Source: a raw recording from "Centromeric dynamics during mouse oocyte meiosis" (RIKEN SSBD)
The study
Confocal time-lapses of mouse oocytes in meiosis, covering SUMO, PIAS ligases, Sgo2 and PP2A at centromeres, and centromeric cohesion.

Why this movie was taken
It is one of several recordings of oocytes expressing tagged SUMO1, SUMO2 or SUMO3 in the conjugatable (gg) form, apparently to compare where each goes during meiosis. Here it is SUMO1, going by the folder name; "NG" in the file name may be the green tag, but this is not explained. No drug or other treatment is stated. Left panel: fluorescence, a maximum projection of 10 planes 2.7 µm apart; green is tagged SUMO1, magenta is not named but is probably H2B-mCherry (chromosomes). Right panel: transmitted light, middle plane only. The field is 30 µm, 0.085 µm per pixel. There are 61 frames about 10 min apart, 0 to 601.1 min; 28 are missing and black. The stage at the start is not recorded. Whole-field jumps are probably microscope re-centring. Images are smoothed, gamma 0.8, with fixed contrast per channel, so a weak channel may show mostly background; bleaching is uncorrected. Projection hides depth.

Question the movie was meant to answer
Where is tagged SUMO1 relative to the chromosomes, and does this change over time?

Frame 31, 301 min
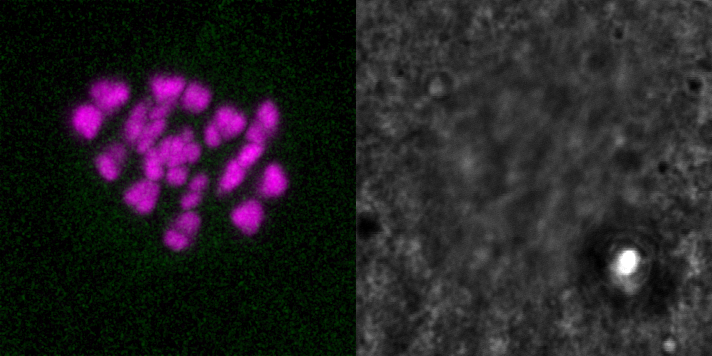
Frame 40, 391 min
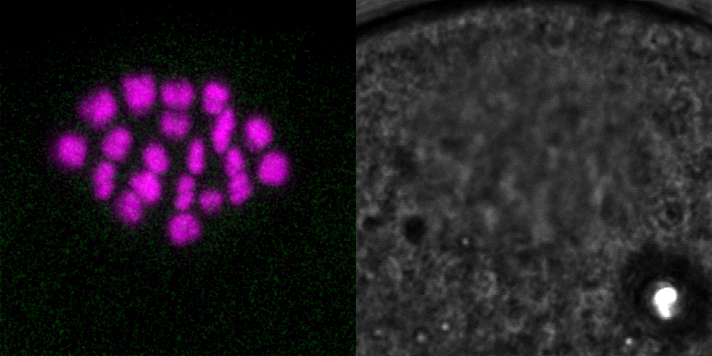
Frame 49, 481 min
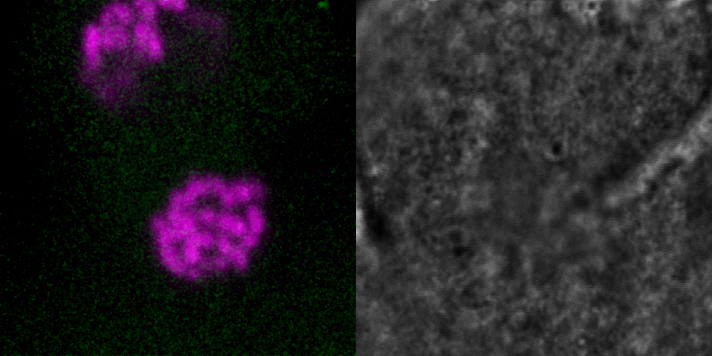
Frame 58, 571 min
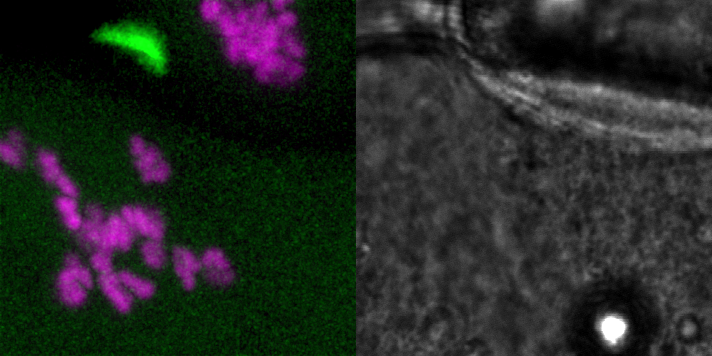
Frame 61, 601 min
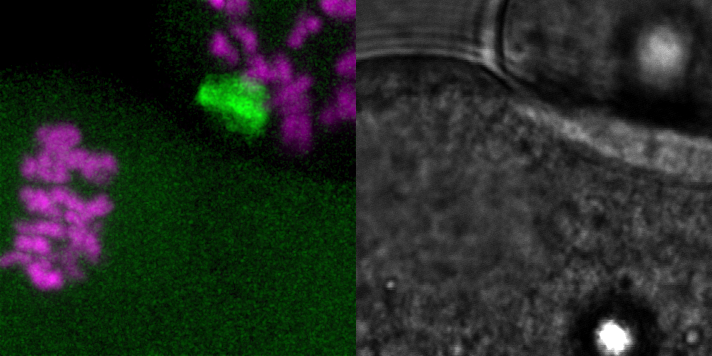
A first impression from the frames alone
A large SUMO1-rich crescent forms at the division site, travels with the polar body and opens into a broad patch. Seen: by the notes, an arc about 5 µm wide with a nearby spot is present at 501 min. At 571-581 min a much brighter crescent, convex away from the oocyte, lies in the otherwise dim cleft. By 601 min it has moved with the polar body and become a wide patch with uneven, ridge-like texture. It far exceeds the SUMO1 haze in either cell. Known: mouse oocytes form a midbody cap bulging toward the polar body, then a remnant (PMC10654508). Inference: midbody material is heavily sumoylated or traps SUMO1-modified proteins long after abscission should be under way. Turning face-on could explain the late widening. Local accumulation of free tagged SUMO1 cannot be excluded.

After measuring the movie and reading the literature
SUMO gathers in the egg's midbody
In all four dividing mouse eggs where the late division site could be seen, tagged SUMO (a small protein that cells attach to other proteins) gathered where the first polar body pinches off, in a structure that is probably the midbody, but whether it is attached to midbody proteins was not tested.

First, what could not be tested: the dataset has no midbody marker, no tag-only or non-conjugatable SUMO and no z-stacks. Neither midbody identity nor sumoylation can be proved here.

When a mouse oocyte divides, a small polar body is pinched off and a midbody forms in the bridge. The movie asked where tagged SUMO1 goes. Late on, it goes to the division site, and so it does in 4 of 4 oocytes whose late site is in view: three with SUMO1, one with SUMO2. Two other opened movies never reach that view.

In the main movie nothing is there at 481 min. At 501 min there is an arc about 5 µm across, convex away from the oocyte chromosomes. After a gap in the frames, a crescent 4.5 to 6 times brighter than the cytoplasm lies at the polar-body edge from 571 to 601 min. Its area grows 39%, its mean falls 12% and its integrated signal rises 22%. The red channel is nearly empty there. A maximum projection could not invent this object, but it can mislead about depth, widening and growth.

The best explanation is the meiotic midbody and then its remnant. PMC10654508 describes a cap bulging towards the polar body, which regresses and leaves a remnant between the two cells. Place and stage match.

Several measurements go against a stronger reading. A clear crescent is seen in one oocyte of four. In the main movie the ratio to cytoplasm falls from 7.0 to 4.5, and the object's 3.6-fold growth is little more than the cytoplasm's 2.9-fold. In the SUMO2 oocyte the signal first rises 5.4-fold against 1.4-fold in cytoplasm, which speaks for recruitment, but then falls by about a third. In L3 no plate is seen at frame 53 with chromosomes already far apart. The object also slides about 10 µm along the cleft, so travel with the polar body is not shown.

'Heavily sumoylated' is therefore untested. Trapping or local translation of the injected construct is a serious rival. Left-over nuclear-envelope-like SUMO1 bodies are less likely: they are gone by 301 min, and the SUMO2 oocyte forms the plate without showing them.

The source, probably Ding et al. 2018, could not be read, and its Figure 1E may show this. SUMO at the mitotic midbody is already stated in PMC7390632, and SUMO1 has been linked to oocyte cytokinesis (PMC8206635). Key oocyte papers were closed. What is left is a repeated extension of a known localisation to living mouse oocytes.

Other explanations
1. Trapping or local translation of the injected fluorescent construct in a dense, translationally active midbody. For: midbody translation is reported; in the main movie the object grows 3.6-fold while cytoplasm grows 2.9-fold, so its growth needs little beyond rising expression. Against: in L16 the object rises 5.4-fold against 1.4-fold in cytoplasm; red does not accumulate there, a weak point because H2B binds DNA. About 35%. It shares the midbody location with the main explanation; a tag-only or non-conjugatable control would decide.

2. Nuclear-envelope remnants, annulate lamellae or RanGAP1-type SUMO1 bodies like those seen at 90-270 min, gathered at the division site. For: similar brightness, and the spot at frame 51 could be one. Against: those bodies are gone by 301 min, and the SUMO2 oocyte shows no comparable bodies in the prometaphase frames viewed yet forms the plate (one oocyte, a different paralogue). About 12%.

3. Polar-body degeneration product. Against: present at the first late frame available in the main movie. About 4%.

4. Debris, bleed-through or a refractile object. Against: essentially green only, repeats in four oocytes at the same place and stage. About 2%.

5. Made by projection, averaging or missing frames. A maximum projection cannot create a green object several times brighter than both cells, but it can put an object above or below the cleft onto it, and it affects the shape, area and integrated values. Missing frames hide the growth. Presence is safe; exact compartment, widening and growth are not.

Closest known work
Nearest opened: PMC10654508. Mouse oocyte midbody with an MKLP1/RACGAP1 cap bulging towards the polar body, gone by late telophase, then a remnant between egg and polar body. Same: place, stage, persistence, and in one of our four oocytes the curvature. Differs: SUMO does not appear in the passages read.

Nearest for SUMO: PMC7390632 (opened). States, citing Fu 2005, Nie and Boddy 2016 and Pelisch 2017, that SUMO accumulates at the midbody during cytokinesis, and shows KIF4A SUMOylation regulates abscission. Differs: human mitotic cells.

Left as new: only that tagged SUMO1 and SUMO2 mark this site in living mouse oocytes and remain for up to 100 min of viewing.

Others opened, passages only: PMC8206635, review saying SUMO1-mediated spindle assembly and cytokinesis in mouse oocytes are regulated by PLK1 SUMOylation (Feitosa 2018, original not opened). PMC6679583, SUMO in the ring domain and between separating chromosomes in C. elegans oocytes. PMC4616058, SENP3 between separating chromosomes and SUMO-1 at spindles. PMC11496499, Aurora-B and SUMO-2/3 in mouse oocytes. PMC9194678, SUMO with PML around oocyte chromosomes. PMC2265688, review linking SUMO to cytokinesis.

Not opened: PMC3322456 (Wang 2010, SUMO pathway in mouse oocytes; tried, not open); Yuan 2014 (SUMO-1 in mouse oocytes; seen only in a reference list). Either could already report this.

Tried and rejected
- Saturation or display scaling as the cause: rejected for presence (2-17% saturated).
- Bleed-through from red: rejected.
- Field drift as the cause of the late motion: oocyte edge nearly static. Whole-image registration gave inconsistent shifts and was not used.
- A global threshold failed in L6 against high cytoplasmic haze; a cell-relative threshold was used, with L6 and some L3 values cut by the field edge.
- Green-red correlation within the object (0.04 to 0.81) was not used because red is very low.
- Steady build-up as a general claim: dropped. It is not seen in L16 after frame 47, and in the main movie it largely follows cytoplasmic level.
- Cap identity throughout: dropped (curvature 1 of 4; persistence conflicts with cap regression).

